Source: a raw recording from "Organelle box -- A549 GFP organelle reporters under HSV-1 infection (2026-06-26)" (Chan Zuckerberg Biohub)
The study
Live A549 human lung adenocarcinoma cells, each well carrying one GFP-tagged organelle marker, are filmed uninfected or with mCherry-tagged herpes simplex virus 1 (HSV-1) added at MOI 3. For this marker there are 32 infected fields (wells B5, C5) and 9 uninfected fields (well A5). Fields of one well may overlap and are not independent replicates.

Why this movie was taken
It is one field of a collection made to follow organelle markers with and without infection; it was not chosen for what it shows and may be uneventful. This field had virus added. Four panels: top left, GFP-tagged G3BP1 (stress granule marker), maximum projection that may not span the cells' whole depth; top right, label-free phase reconstructed from brightfield, one plane; bottom left, the virus's mCherry, which reports infected cells, one plane; bottom right, Hoechst (DNA), one plane. Spinning-disk confocal, 0.352 µm per pixel. Seven frames at 0, 3, 6, 9, 12, 15 and 18 h after virus was added; cells can move, divide or detach unseen between frames. Fluorescence is shown at fixed contrast with gamma 0.7, and the brightest parts can saturate. Bleaching, drift and focus are not corrected.

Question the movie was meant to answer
Do G3BP1 distribution, cell shape, nuclei and viral mCherry signal change over 18 h after HSV-1 is added, and if so, when and in which cells?

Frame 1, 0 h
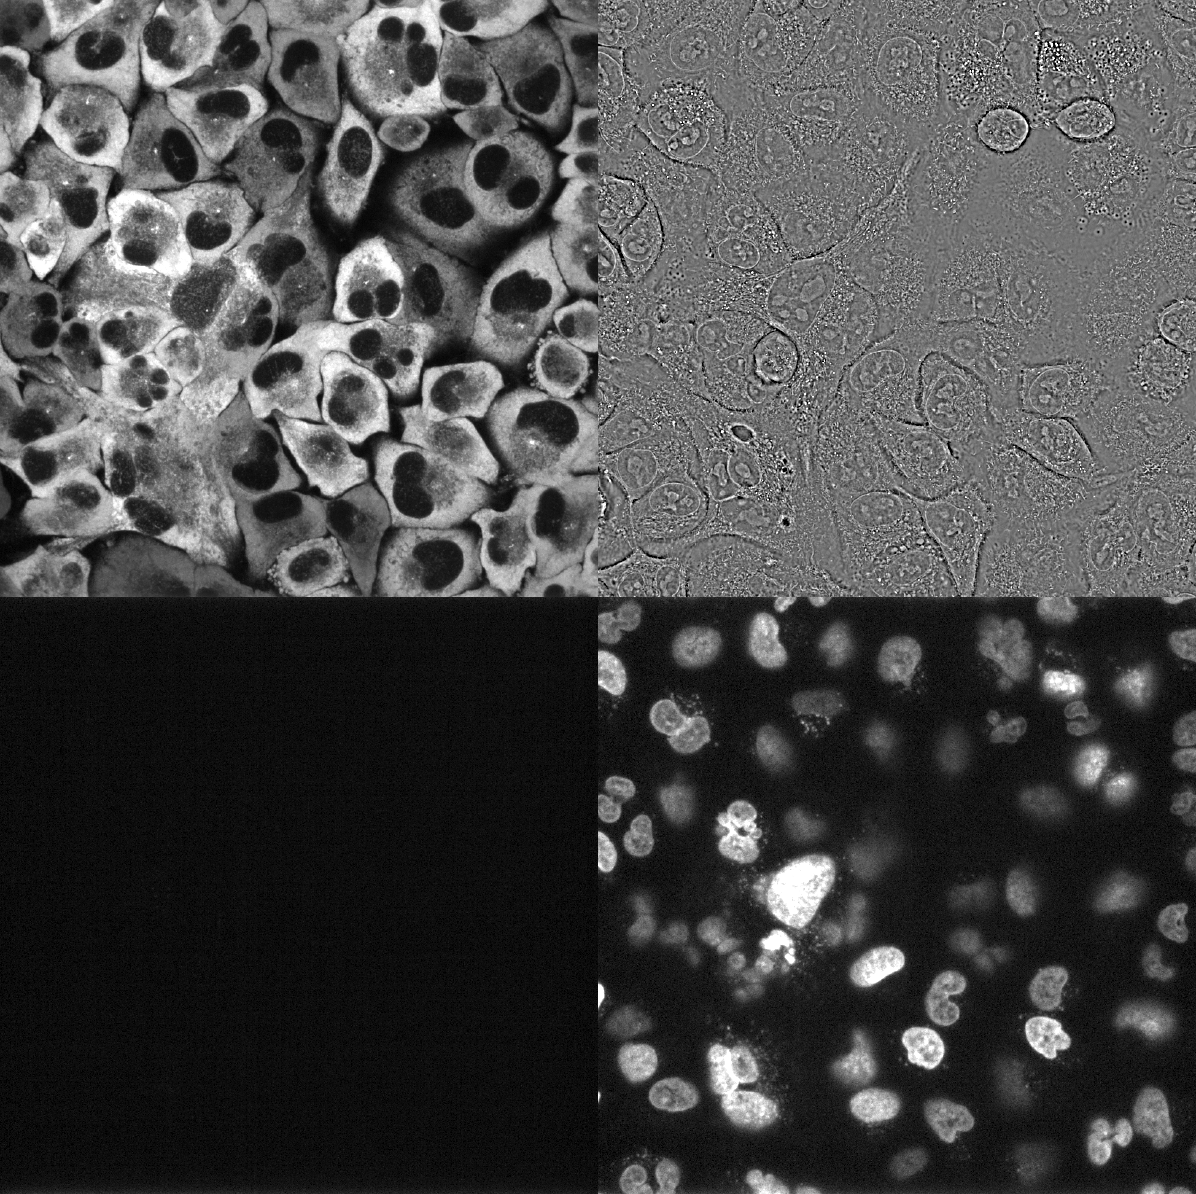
These A549 lung carcinoma cells are an almost confluent sheet in which HSV-1 has only just been added, so this frame is effectively the pre-infection baseline. G3BP1 is an RNA-binding protein that normally stays dispersed in the cytoplasm. When stress blocks translation initiation, for example through PKR and eIF2α phosphorylation, it condenses with stalled mRNAs into stress granules. In other work, HSV-1 often restrains this response through proteins such as ICP34.5, Us11 and vhs, so granules may or may not appear here.

G3BP1 now fills the cytoplasm diffusely and is largely excluded from nuclei, which stand out as dark ovals. Its level differs between neighbours, probably reflecting both expression and cell thickness. A few cells hold one or several small bright foci, too sparse to call a stress response. No cell shows mCherry above background, as expected before viral gene expression.

The culture is already irregular: many nuclei are lobed or fragmented, several cells seem multinucleate, and one has a giant, intensely Hoechst-stained nucleus. A few cells are rounded, perhaps dividing or loosely attached. Such features later cannot by themselves be blamed on virus; the useful test is whether changes follow mCherry in individual cells.

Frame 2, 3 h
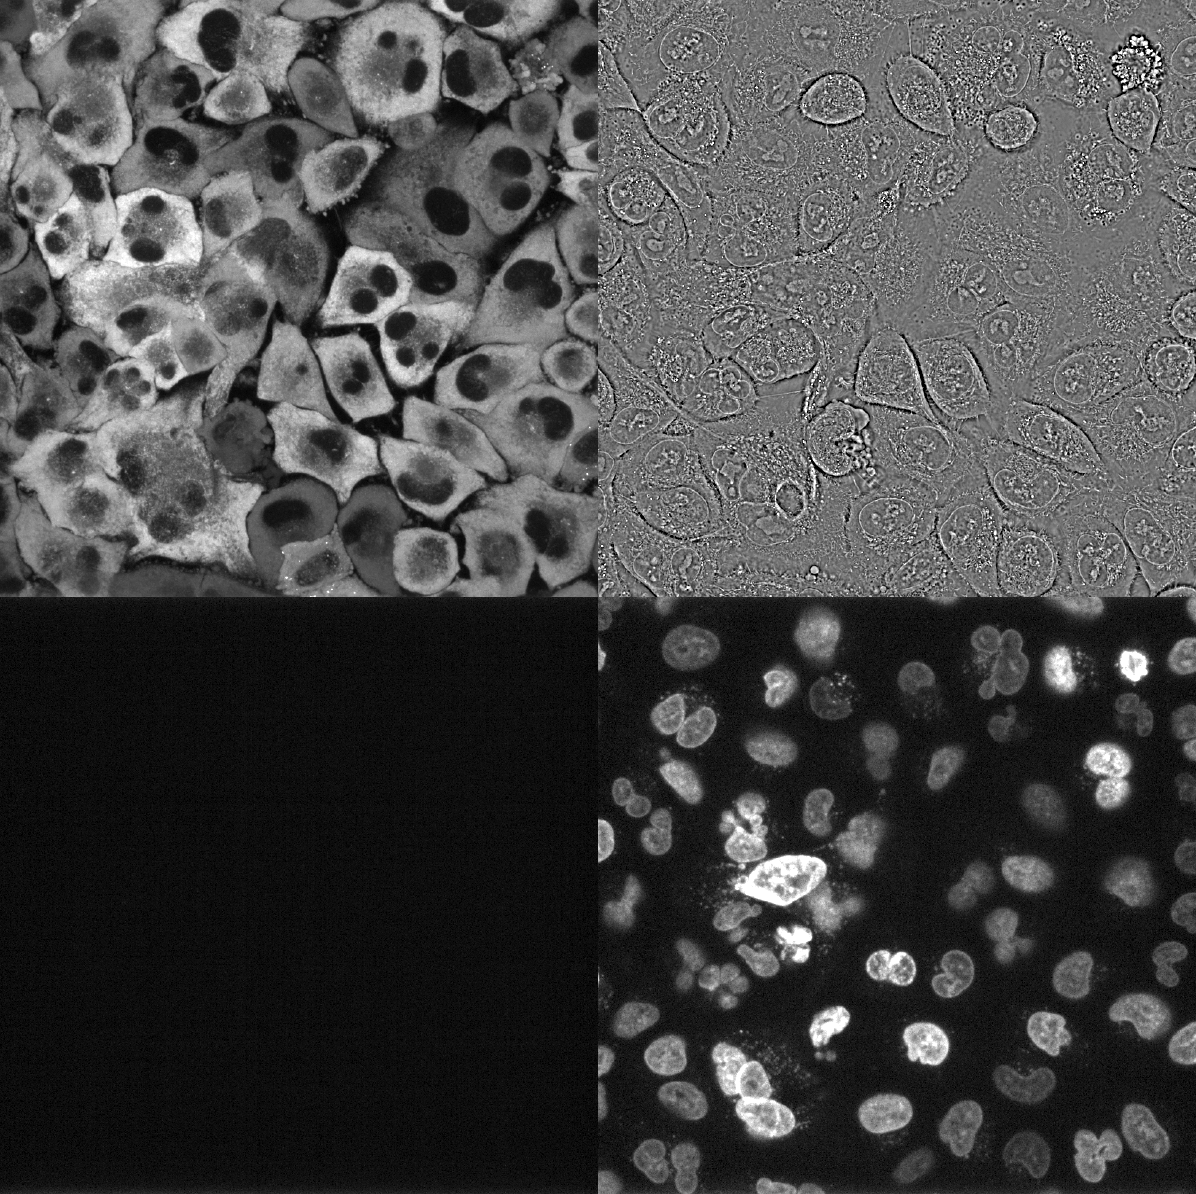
The sheet is still in the silent early phase of infection. No cell shows mCherry above background, and G3BP1 stays dispersed through the cytoplasm, with no sheet-wide granule response. At 3 h, incoming genomes may already be driving immediate-early and early genes in some nuclei, but neither reporter can show that here. Either the mCherry-tagged product has not yet accumulated or few cells are infected.

Two cells do appear to be dying. One, among the weakly G3BP1-labelled cells, has rounded and blebbed over a compact, bright nucleus; another has broken into a knobbly cluster around condensed DNA. This looks like apoptosis, but neither has mCherry and the culture was already irregular, so virus cannot be blamed. One small cell near them now carries several sharp G3BP1 foci at its edge, possibly local granules or debris.

Elsewhere, cells shift and retract slightly, opening gaps. The giant nucleus looks coarser, but many nuclei are also sharper, so focus could explain it.

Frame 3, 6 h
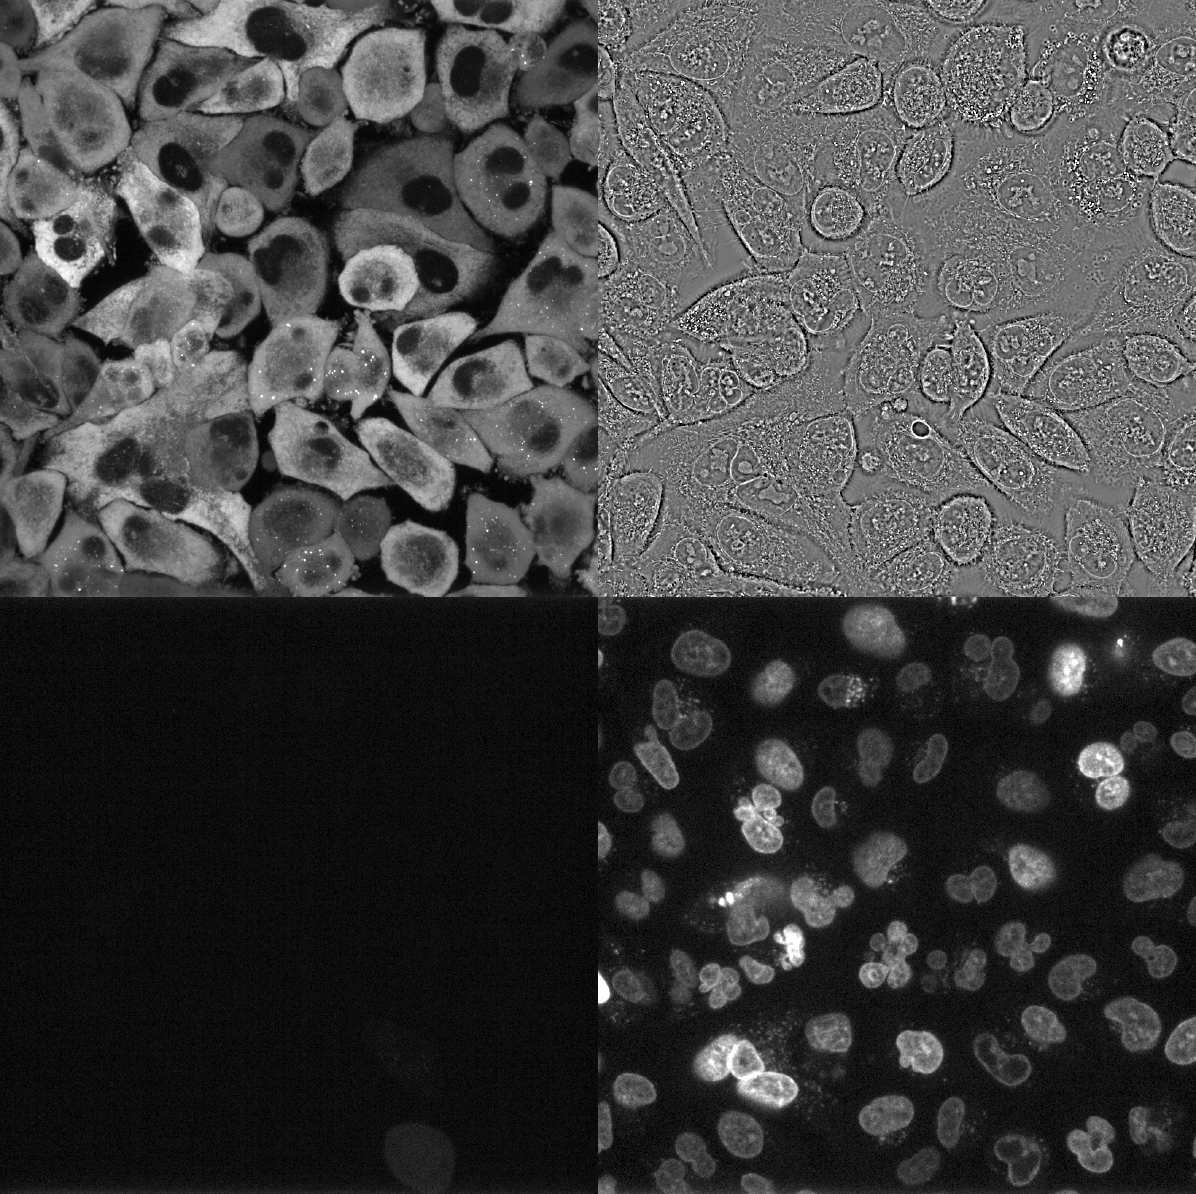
The first cells have now entered visible viral gene expression, while G3BP1 is condensing mostly in others. One compact, rounded cell near the field's lower edge carries weak mCherry throughout its body, and an elongated neighbour is barely above background. Both keep smooth, dispersed G3BP1, whereas about a dozen mCherry-negative cells have gained clusters of small bright foci in the cytoplasm; strong foci across the field rise roughly threefold from 3 h. This fits HSV-1 restraining granules once its proteins accumulate, but two cells prove little. Uninfected fields of the same experiment show no such rise, so the foci are unlikely to be a general culture stress; they may be stress granules in cells sensing virus before the reporter shows.

Both mCherry-positive nuclei have a dim interior inside a sharp Hoechst rim, perhaps viral replication compartments displacing host chromatin, though both were already dim at 3 h.

The blebbing cell and the giant bright nucleus are gone from their places, leaving small Hoechst-bright fragments near the latter, so those cells probably broke up, detached or moved. The remaining cells are drawing apart, including many without mCherry, whereas the uninfected cells, which began sparser, are still closing their gaps.

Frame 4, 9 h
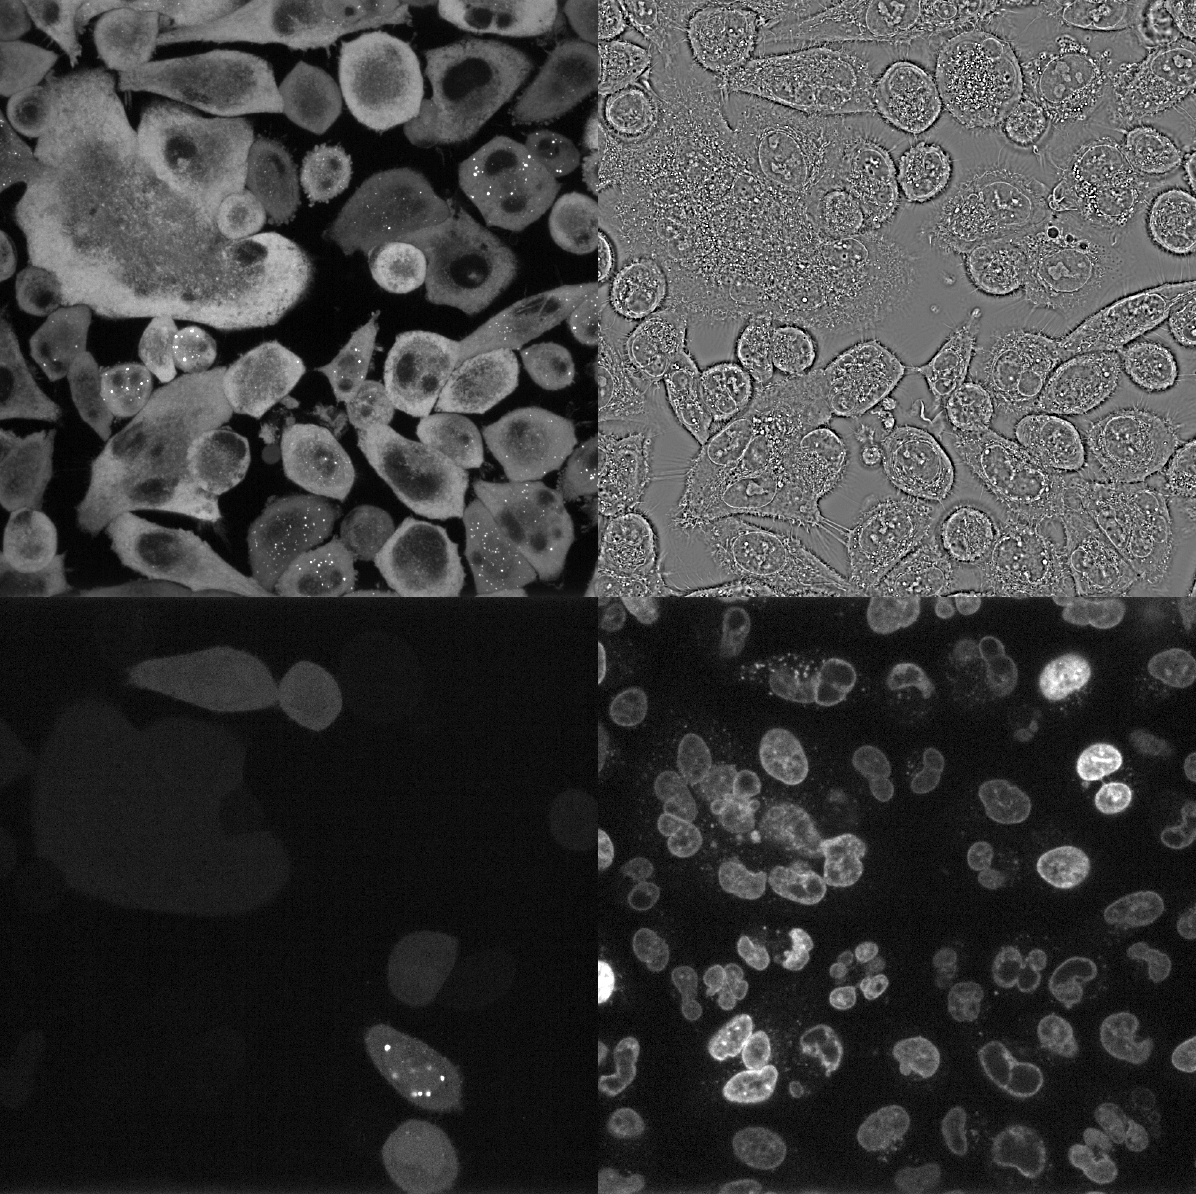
Infected cells are now apparently fusing with neighbours, and expression has spread to about a quarter of the cell area. Where separate cells lay at upper left, one vast cytoplasm holds roughly ten clustered nuclei, with even, weak mCherry and diffuse G3BP1. Loss of the borders favours fusion over a pre-existing giant cell moving in; one cell still outlined in G3BP1 already shares the same mCherry level. HSV-1 glycoproteins at the cell surface (gB, gD, gH/gL) can drive this; its dim mCherry may be one cell's product diluted among uninfected partners.

Several individual cells also carry mCherry. The elongated cell near the lower edge, barely positive at 6 h, has brightened and contains sharp mCherry puncta, perhaps virion or assembly clusters; its two nuclei remain dim inside a Hoechst rim. In the compact cell beside it, mCherry is already about 1.3 times higher in the hollow nucleus than in the cytoplasm.

The inverse pattern holds: clearly mCherry-positive cells and the syncytium lack distinct G3BP1 foci, whereas foci have brightened or appeared in several mCherry-negative cells, where they are at least three times denser. This strengthens, without proving, viral suppression of granules. Rounding and widening gaps involve both groups. Uninfected cells keep spreading over the same hours, so infection not yet reported by mCherry, or signals from infected neighbours, probably contributes.

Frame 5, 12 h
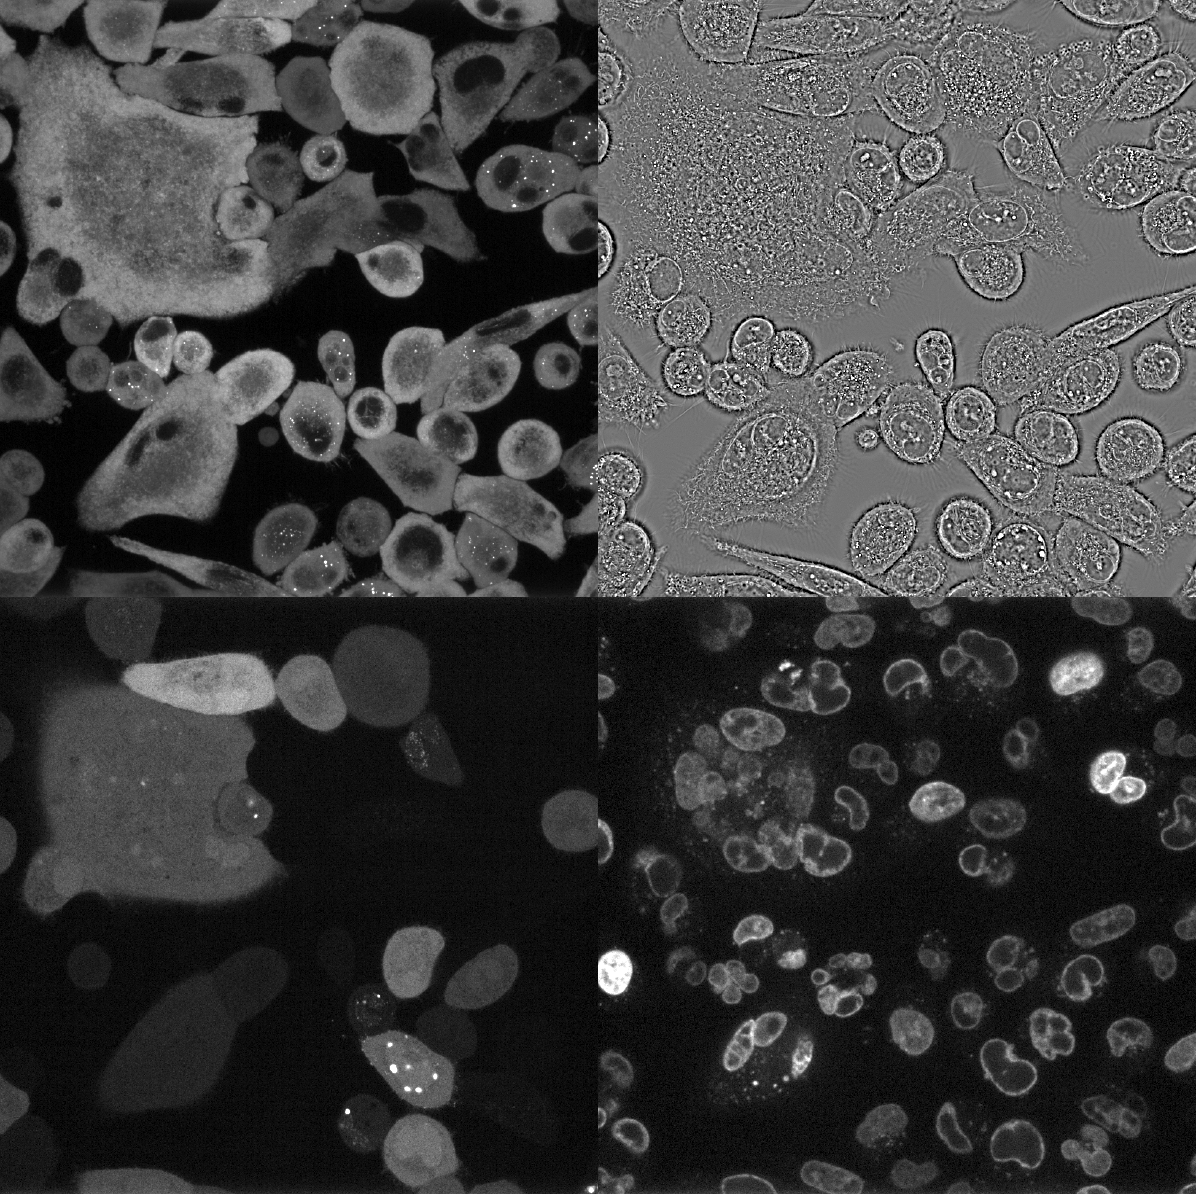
HSV-1 gene expression is accelerating and reaching many more cells, now about half of the cell area. The elongated cell along the syncytium's upper edge has brightened strongly in mCherry, and its large round neighbour but one is now clearly positive. Several cells carry mCherry puncta over weak diffuse signal, perhaps assembly clusters or virus taken up from outside.

The syncytium has brightened too and lost its last internal G3BP1 border. A second fusion is likely in the large, already multinucleate spread cell below it: a round cell lying against it, faintly mCherry-positive at 9 h when the spread cell was not, is no longer separate, and mCherry now fills the shared body evenly. An attached neighbour keeps its own border and dimmer mCherry, so it has probably not fused.

Nuclear takeover now follows viral expression closely. About 60% of measured nuclei in mCherry-positive cells are hollow, with Hoechst pushed to the rim, against very few in negative cells and none in uninfected fields. The large round cell's nucleus has newly hollowed; the compact cell near the lower edge was hollow earlier, and its nucleus holds about 1.4 times the mCherry of its cytoplasm. This supports expanding replication compartments displacing host chromatin.

Strongly positive cells still lack clear G3BP1 foci, which persist in several mCherry-negative cells. Some negative cells have lost theirs, however, so dissolution alone does not demonstrate viral suppression.

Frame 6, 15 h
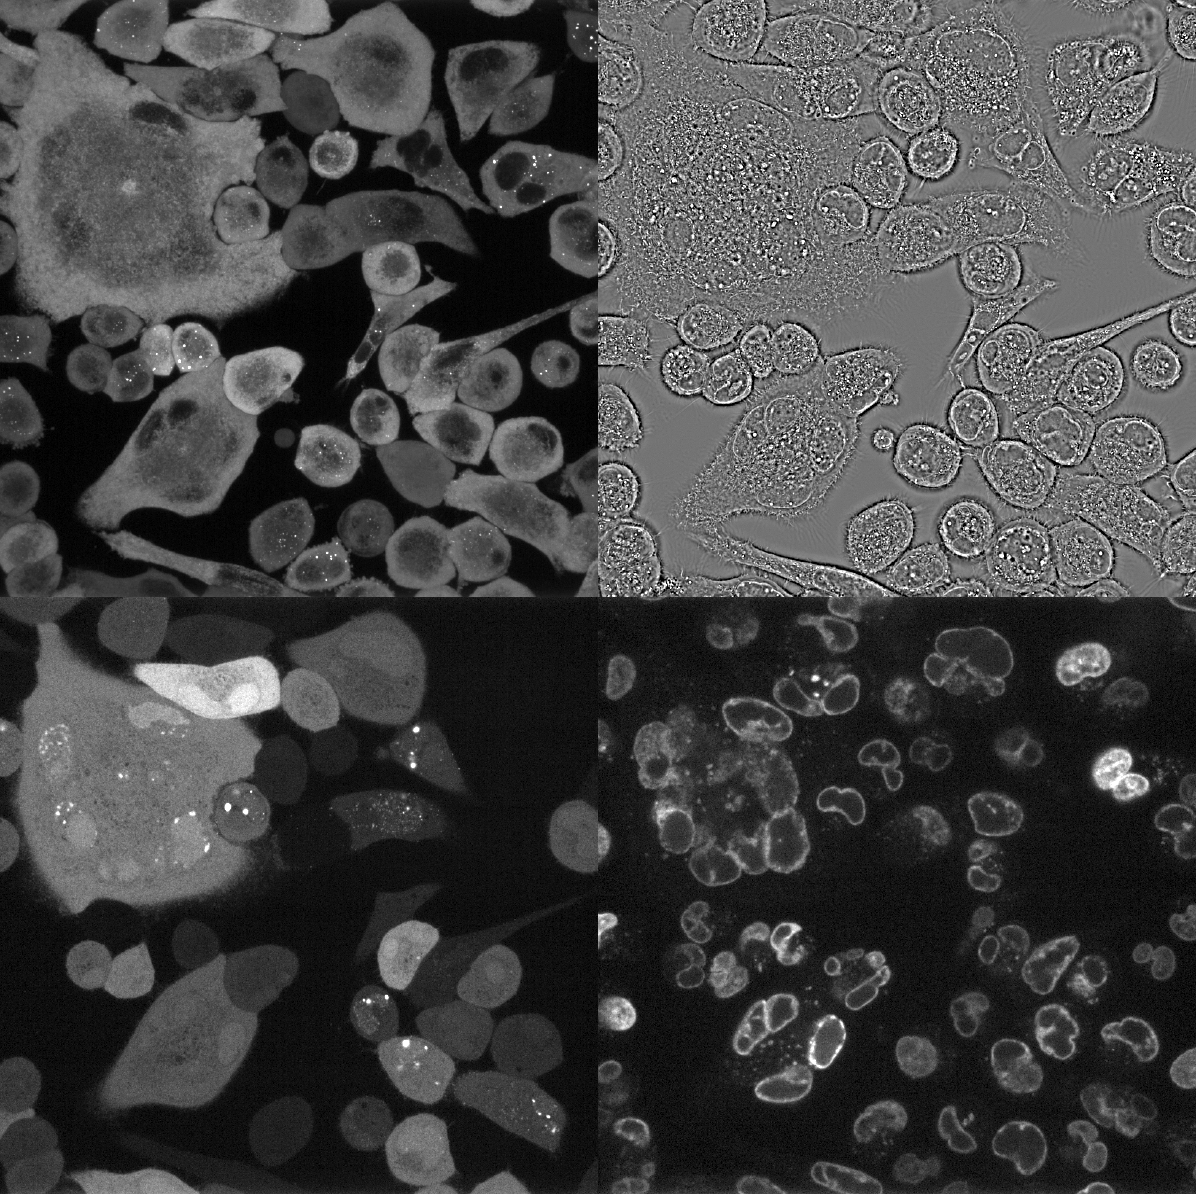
Viral product is now accumulating in many more nuclei, as it already had in the compact cell near the lower edge. In the syncytium, mCherry has risen and now concentrates in several nuclei, some filled evenly and some studded or flanked by puncta, which have increased from a few to about thirty. These match nuclei whose Hoechst is hollowed to a rim and which are arranged in a ring around a new central G3BP1 spot. The elongated cell above, the brightest in the field, also has mCherry-rich nuclei. This fits viral products collecting in replication or capsid-assembly compartments, though the tagged protein is unknown.

Many more cells are weakly positive. In the spread cell below, mCherry has risen and four nuclei are now visible, all hollow. It held three at 9 h beside the one-nucleus round cell, which supports their fusion. Its attached neighbour keeps a clear border and dimmer mCherry, so that cell remains separate.

The brightest cells and syncytium still lack distinct G3BP1 granules. However, a small round cell near the spread cell, recognisable by its bright irregular nucleus and carrying foci since at least 9 h, shows strong foci just as faint mCherry appears, and a neighbour keeps foci as its mCherry rises. Granules can therefore coexist with low viral expression; suppression, if real, probably comes later.

